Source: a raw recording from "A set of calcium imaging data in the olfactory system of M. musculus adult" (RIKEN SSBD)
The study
In vivo two-photon GCaMP imaging of sensory neurons, their axon terminals in glomeruli, and mitral/tufted cells, comparing activity during nasal airflow (natural breathing, artificial sniffing or continuous flow) and odors at several dilutions.

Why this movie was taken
It is one of many odor trials, scanned as a narrow strip at about 28 Hz to follow single sniff cycles. A tracheotomized mouse receives artificial sniffing, one cycle per 0.6 s (inferred), and benzaldehyde, 1:100 (inferred from the label), for 12 s. Onset is about 55 s, inferred and not recorded, so the end would be near 67 s. GCaMP3 (brighter when calcium rises) is in mitral/tufted cells, probably dendrites in glomeruli (inferred). Both panels show the same 465 x 24 µm strip. Top: gray fluorescence. Bottom: dF/F against the 48-53 s mean; black no change, red +30%, yellow +80%, white +150% or more, blue -25%, cyan -50%. The 259 frames, 0.108 s apart, each average 3 scans and cover 48.0-75.9 s of 81 s. The dF/F is blurred by 4 µm; there is no motion or bleaching correction.

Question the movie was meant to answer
Does calcium change along the strip around the odor period, where, in which direction, and with what timing relative to the sniff cycle?

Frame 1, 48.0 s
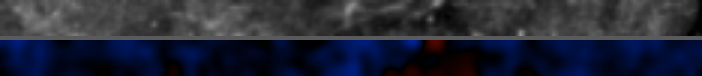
Mitral and tufted cells, the output neurons of the olfactory bulb, are near rest here, driven at most by sniffed air. Each normally sends a primary dendrite into one glomerulus, where axons of sensory neurons sharing one odorant receptor release glutamate onto its tuft. Periglomerular and short-axon cells shape that drive, and granule cells inhibit the lateral dendrites and somata. Depolarization admits calcium through voltage-gated channels and NMDA receptors, so GCaMP3 brightens with excitation; inhibition shows as dimming only if it cuts ongoing activity. Airflow alone can drive sensory neurons, partly through their mechanosensitivity, so each artificial sniff may impose a rhythm before any odor. Benzaldehyde, expected near 55 s, will test whether odor adds to, retimes or suppresses that rhythm.

The strip holds patches of diffuse, mottled neuropil, probably glomerular tufts, separated by a darker gap crossed by bright, thin processes that may be dendrites. Most of the neuropil sits slightly below its own pre-odor mean, with a weak rise confined to the gap. Such a shared, shallow dip would fit the low-calcium phase of a sniff cycle, but one frame cannot separate that from slight tissue movement or noise, and in the dim gap small fluctuations yield large fractional changes.

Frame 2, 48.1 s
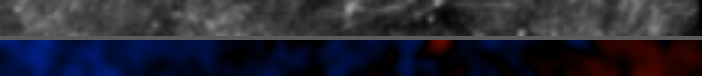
The mitral/tufted dendrites in the neuropil farthest beyond the gap may be starting a sniff-driven calcium rise. Within about 0.1 s that patch moves from about 5% below its pre-odor mean to about 5% above it, while the neuropil across the gap stays low. If real, this is airflow acting without odor: sensory axons entering that glomerulus would release glamate onto the tufts and depolarize them, letting calcium in. Neighbouring tufts could lag or respond less because their receptor type, and so their sensitivity to airflow, differs.

The earlier idea of one shared low phase is therefore weakened, as the patches already differ. Most of the weak rise in the gap has faded, leaving one small spot, as expected if it was largely noise in dim tissue. A slight tilt or focus change could also brighten one end; a return about every 0.6 s would favour sniff coupling, although breathing-locked movement could mimic it.

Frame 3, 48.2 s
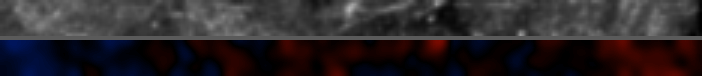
Mitral/tufted dendrites across most of the strip now seem to be joining the calcium rise that the patch beyond the gap showed first. That patch holds its small elevation, while the neuropil on the near side of the gap climbs from below its pre-odor mean to around or just above it; only the tufts at the opposite end remain clearly low, and less so than before. This favours a shared drive, probably one sniff of air, reaching tufts with different delays or strengths. Airflow sensitivity of each glomerulus's sensory axons could set those differences, as could local inhibition by periglomerular cells.

An orderly wave along the strip is not established, since the middle is a patchwork and the steps are only about 5%. The bright processes in the gap stay in place, arguing against a large sideways shift, but slight focus drift or blood-flow changes could also lift broad areas together.

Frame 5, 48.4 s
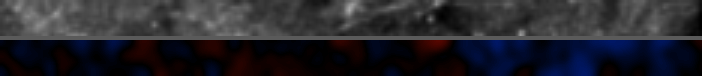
The mitral/tufted dendrites beyond the gap appear to leave their calcium rise first, while those on the near side are still at or near theirs. The far neuropil falls from about 5% above its pre-odor mean to roughly 5% below within 0.2 s. The near-side neuropil beside the gap strengthens slightly for one step, then fades toward its mean, and the opposite end climbs from clearly low to mixed, near-baseline values. Such staggering fits one sniff reaching glomeruli at different phases, probably because their sensory axons differ in airflow sensitivity, with periglomerular inhibition perhaps ending the early response.

The far patch's fall is about as fast as its rise. GCaMP3 can report such a fall, as its signal decays in roughly 0.2 s after calcium transients in heart cells (PMC4630588), though slight focus drift or tilt remains possible. The small spot beside a bright process in the gap persists, so it is not just frame-to-frame noise, but a slight offset there could produce it.

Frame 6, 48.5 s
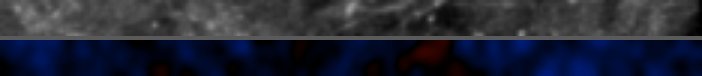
The mitral/tufted dendrites on the near side of the gap now appear to follow the far ones into a low-calcium phase. Their neuropil drops within one step from mixed, near-baseline values to mostly 2-7% below its pre-odor mean, while the far patch stays low. The strip again resembles 48.0 s, about 0.5 s earlier, close to the inferred 0.6 s sniff. One rise and fall therefore fits a single cycle of airflow: glutamate release from the sensory axons probably wanes between inhalations, and pumps and exchangers then clear dendritic calcium. Only a repeat would show that it is rhythmic.

The dim tissue of the gap has stayed about 1-4% above its mean through the whole cycle, at crest and trough alike. Its spot is therefore better read as noise or a slow offset than as dendrites active in a different phase. A small focus shift in time with the sniff could still dim the tufts, so that alternative stays open.

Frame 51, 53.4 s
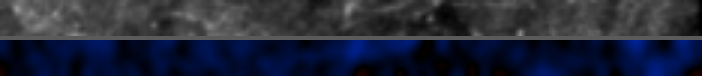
The mitral/tufted dendrites remain in their pre-odor state and repeat the earlier cycle of rise and fall, which now looks like a recurring airflow rhythm with a period of about 0.6 s. The far neuropil again rises first, reaching about 4-7% above its mean near 53.0 s. The near-side tufts follow by 0.1-0.2 s as the outermost far tufts dim. By 53.4 s nearly all the neuropil is again about 2-7% low, much as at 48.5 s, with no lasting gain or loss.

The repeated order makes chance noise unlikely. Over these cycles the tufts just across the gap trail the outermost far tufts by about 0.1 s and the near-side ones by about 0.11-0.16 s, which suggests that each glomerulus has its own sniff phase, probably set by its sensory axons and local inhibition. Within the far patch, tufts beside the gap stay elevated longest, so tufts may differ even there. The gap's earlier elevation has gone. The tissue does not move measurably sideways in step with the sniff, so only a change of focus could still contribute, and one shared focus shift would not readily give different phases.

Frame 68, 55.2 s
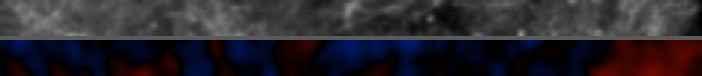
The mitral/tufted dendrites are still following the airflow rhythm, and no odor response is yet distinguishable near the inferred benzaldehyde onset. The outermost far tufts rise first, at 54.7 s. Those beside the gap and on the near side follow at 54.8-54.9 s as the leaders fade, and most neuropil is low by 55.1 s. At 55.2 s the outermost tufts are again about 10% above their mean while the rest remains mixed or low. This return after 0.5-0.6 s fits the next sniff beginning in the same place, so odor is not needed to explain it.

Tufts beside the gap rise with the near side, suggesting that the far neuropil holds at least two glomerular inputs with different sniff phases. The opposite end only just regains its mean, but it starts about 11% below it. Its swing of about 9% is as large as elsewhere, so its low level is a slow sag rather than a weak airflow drive. A small spot bordering the outermost tufts outlasts their rise, perhaps a slower dendrite, though it lies at the strip's edge, where slight movement could bring it into view.

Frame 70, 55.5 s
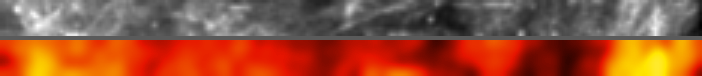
The mitral/tufted dendrites now respond far more strongly than in any earlier sniff shown, so benzaldehyde has probably reached the sensory neurons. The outermost far tufts jump from about 10% above their mean to nearly 50% at 55.4 s and about 70% at 55.5 s, over 80% in the brightest dendrites. The opposite end starts near or below its mean and reaches about 60%, and more in places, while most near-side neuropil and the tufts beside the gap lag by about one frame, reaching 30-40%. The rise builds on the sniff that had just begun and keeps its leader, as expected if odor adds glutamate release to airflow drive.

The opposite end, where air alone drove a swing of ordinary size, is among the most odor-responsive places, so its receptor probably binds benzaldehyde well. A stretch within the far patch stays near 10-15%, supporting separate inputs there. Fine processes brighten in place, so movement cannot easily explain this, although out-of-focus neuropil may broaden the weaker rise.

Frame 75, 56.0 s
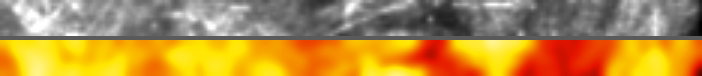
The mitral/tufted dendrites complete their first strong odor-driven sniff cycle and begin a second, larger one before calcium has cleared. The near-side tufts keep climbing to about 55-75% by 55.7 s, while the outermost far tufts already fall from about 70% to about 40% by 55.8 s, preserving their earlier phase difference. Most neuropil troughs at about 40-60%, well above its pre-odor mean. Nearly the whole strip then brightens strongly at 56.0 s, about 0.6 s after the first surge. Slow clearance by pumps and by GCaMP3 itself probably lets successive sniffs sum, and nasal odor concentration may still be building.

The tufts beside the gap hardly dip, pass 55% by 55.9 s and reach about 80% at 56.0 s, 100% at their brightest. They and the opposite end now turn upward together with the outermost tufts, a step before the middle of the near side, so the outermost lead has narrowed. The quiet far stretch falls almost to its mean, then jumps to 30-40%. The second sniff may recruit it, but neighbouring out-of-focus fluorescence or a small focus shift could contribute, so its independence is less secure than I suggested.

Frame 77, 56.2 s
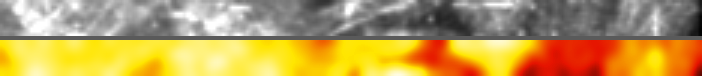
The near-side mitral/tufted dendrites reach the crest of their second odor-driven sniff while the outermost far tufts already leave theirs. Near-side neuropil climbs from about 60-80% above its pre-odor mean to roughly 100% by 56.1 s, then holds or rises slightly at 56.2 s. The outermost tufts stay near 60-80% for one step, then fall to about 45-65%. Their phase lead therefore survives in the decline, even though their onset no longer stood out. Sensory glutamate release probably still outpaces calcium clearance on the near side, whereas the outer tufts' input ends sooner or periglomerular inhibition curtails it.

The second crest exceeds the first on the near side but not in the outermost tufts, so summation differs between inputs. The opposite end and the tufts beside the gap stay near 100%. The quiet far stretch remains near 30-40% between stronger neighbours, restoring some support for a separate, weakly driven input, although it may partly reflect their out-of-focus light.

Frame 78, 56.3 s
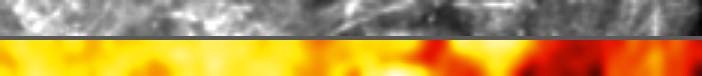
The outer mitral/tufted dendrites keep leaving their second odor-driven sniff, and the opposite end now falls as fast, while those in the middle of the near side and beside the gap stay closer to their crest. The outermost far tufts slip further, from about 60% to 45% above their pre-odor mean, and the quiet far stretch falls from about 30% to 25%. The opposite end drops from about 105% to just under 90%. The rest of the near side and the tufts beside the gap dim by only about 5-10%, to roughly 80-95%, so clearance there has just begun to exceed calcium entry.

The quiet stretch declines with the outermost tufts rather than with its stronger neighbours beside the gap, as it also did after the first odor sniff. It therefore probably shares their early phase: a weaker input with similar timing, or a region lit partly by their out-of-focus fluorescence. Either reading weakens the case for an independent input there. A focus shift alone should not dim neighbouring tufts so unequally.

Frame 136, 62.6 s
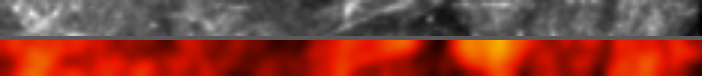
The mitral/tufted dendrites still follow each sniff while benzaldehyde is presumably on, but their odor response has weakened and lost much of its sustained component. Summation peaks with the second and third sniffs, by about 56.7 s, and much of the decline follows within about 2 s. The middle of the near side falls most, from crests near 100% above its pre-odor mean to about 25-35%. The opposite end keeps about 50% and the outermost far tufts fall from about 70% to about 33%, while tufts beside the gap fall from nearly 100% to about 50%. Calcium now nearly clears between sniffs: most neuropil troughs at 5-20% at 62.4 s, against 40-60% after the first odor sniff, whereas tufts beside the gap stay near 25%.

Sensory-neuron adaptation is a strong candidate: in other mice, weaker glomerular responses after a long odor pulse were traced to the periphery (PMC4585128). Presynaptic inhibition of the terminals, recruited bulbar inhibition and falling odor delivery could also contribute. Bleaching may add a little, but would not shrink the near side's sniff-to-sniff swings by about half.

The outermost tufts still lead, rising one step before most near-side tufts at 62.5-62.6 s. Their lead averages only about 0.04-0.08 s, shorter than before odor, perhaps because odor makes glutamate release start more abruptly everywhere. The unequal decline suggests adaptation or inhibition differs between glomerular inputs.

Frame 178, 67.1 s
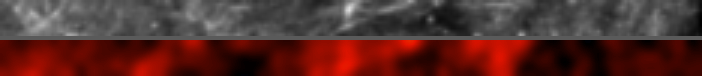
The mitral/tufted dendrites have settled into a smaller, nearly steady odor-driven rhythm, with little further loss over the last 4 s until a slightly smaller last crest. At that crest, 66.9 s, the middle of the near side is about 18-25% above its pre-odor mean, the gap's processes about 33%, the opposite end about 37%, tufts beside the gap about 40% and the outermost far tufts about 26%. Adaptation or inhibition therefore probably acted mostly before 62.6 s and now roughly balances the odor drive. Bleaching alone should have continued lowering the signal.

The outermost tufts keep both sides of their early phase. At 66.7 s they and the quiet far stretch have already turned upward while the near side is flat, and by 67.0 s they fade first. Most neuropil troughs at 0-15%, against 5-10% below its mean before odor, so calling calcium nearly cleared was too strong: a small sustained component remains.

Odor offset cannot be judged at 67.1 s, because a normal trough looks the same; the next crest will test it.

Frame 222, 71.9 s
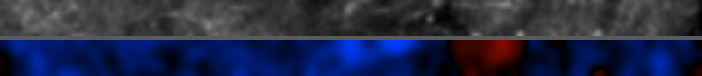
The mitral/tufted dendrites lose their odor-driven calcium elevation within about one sniff, and then part ways. The crest due near 67.4 s is missing at the opposite end and small elsewhere, so about 20 sniffs, or 12 s, carried odor. The opposite end and the bright processes in the gap go straight into an undershoot, about 10-15% below their pre-odor mean from 68 s and up to 20% along the processes. The middle of the near side lingers, still cresting near 10% at about 68 s, and sinks only after about 69 s. By 71.9 s most neuropil is 5-15% low. A smaller sniff rhythm persists, with the far tufts cresting about 0.1 s before the near side at 71.6-71.8 s, so airflow drive and its order survive.

The undershoot could reflect adapted sensory axons, lingering inhibition or reduced spontaneous firing. The opposite end dips alike in three repeat trials, and the darkest gap tissue stays within a few percent of its mean, so uniform bleaching is not the main cause; focus drift remains possible.

The tufts beside the gap do not simply stay elevated. They fall to about their pre-odor mean by 67.8 s, with troughs near zero until about 70 s, then climb slowly to cycle near 5-12%. A new, delayed drive or a release from inhibition fits that better than slow calcium clearance.

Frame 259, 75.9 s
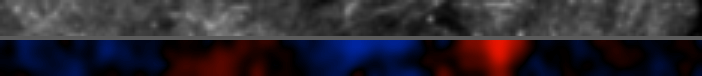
The mitral/tufted dendrites are recovering their airflow rhythm unevenly about 9 s after the presumed odor end. The far tufts, whose crests had sunk below their mean from about 73.3 to 75.4 s, crest weakly again at 75.8 s, and the middle of the near side follows at 75.9 s, about 0.5 s after its previous crest. Those near-side crests now reach roughly 5% above the pre-odor mean, up from slightly below it at 71.9 s, with troughs about 5% below, so that patch is back to about its pre-odor range. Bleaching could not reverse itself, so waning sensory adaptation or inhibition probably contributes. The opposite end and the gap's processes recover more slowly and stay mostly low.

The tufts just across the gap instead step up at about 72.6-72.8 s. Their crests go from about 15% to 25%, 30-35% at their brightest, and their troughs to about 12-15%. They hold this for some 2.5 s, then weaken to about 5-15% by the end. Because they had first returned to their mean after odor, lingering odor is unlikely. The same site climbs late after odor in three repeat trials, though less. A delayed network excitation, a gain in airflow drive or fading inhibition could explain it; local focus drift cannot be excluded.

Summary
Mitral/tufted dendrites sample receptor-specific glutamate from sensory axons in glomeruli, so each sniff can load them with calcium, which local inhibition and clearance then limit. Before odor (48.0-55.2 s), most neuropil cycled by about 10% from trough to crest, once per 0.6 s sniff, with the outermost far tufts leading. At 55.4-55.5 s the next sniff became a much larger rise, probably because benzaldehyde had arrived. By 56.0-56.8 s successive sniffs summed, and near-side tufts and those just across the gap reached about 100%. The response then weakened, much of it within about 2 s, to crests of about 25-50% by 62.6 s, and held nearly steady until about 67 s; adaptation or inhibition probably contributed. It ended within about one sniff, near 67.4 s. The opposite end and the gap's processes fell straight below their mean, the middle of the near side lingered to about 69 s before sinking, and both were recovering by 75.9 s. The tufts just across the gap returned to their mean by 67.8 s, then climbed again, with sniff-linked crests of about 25-30% from 72.7 s that were fading at the end.

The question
This movie answers it largely. Calcium rises along nearly all the strip during odor, strongly at both ends at 55.5 s, and late in the odor most at the opposite end and just across the gap. A stretch within the far patch responds weakly, and no region is suppressed on average during odor. Much of the strip dips below its mean afterward. Sniff timing is well supported: every region follows a 0.60 s period before, during and after odor. The outermost far tufts lead, with near-side tufts trailing by about 0.13-0.16 s before odor, 0.04-0.08 s during it and about 0.11 s after. Absolute sniff phase and odor latency remain unknown, because neither sniff nor valve was recorded. Sideways movement is too small to explain the rhythm; focus drift and bleaching still limit interpretation of slow changes.

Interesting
1. Odor shortens the delay between glomeruli. The near side's lag behind the far tufts roughly halves during odor and grows again afterward, in this trial and three repeats. Stronger, more abrupt glutamate release may bring all tufts to threshold together, although GCaMP3's nonlinearity could contribute. In other work mitral/tufted cells vary widely in inhalation-linked latency (PMC6597857). Fairly sure of the change, unsure of its cause; vary flow and odor concentration independently while imaging sensory terminals in the same glomeruli.

2. Aftereffects diverge. The opposite end undershoots in all four trials, while the tufts just across the gap rise again seconds after returning to their mean; that late rise recurs, usually smaller, in the repeats. Adapted input or inhibition may explain the undershoot, and delayed excitation, disinhibition or a changed response to air the late rise. Lingering odor fits poorly. Fairly sure of the divergence; repeat with blank air, a photoionization detector, a calcium-insensitive reference dye and simultaneous terminal imaging.

3. The sustained component varies over short distances. In the kymograph, one edge of the near-side site sits lower late in the odor than tissue micrometres away, with troughs near 10% against 25%, yet both swing by about 15% with each sniff. The same gradient appears in the repeats, so it probably reflects different dendrites or local inhibition. Moderately sure, given blur; test with sparse labelling, faster indicators and local GABA-receptor block.

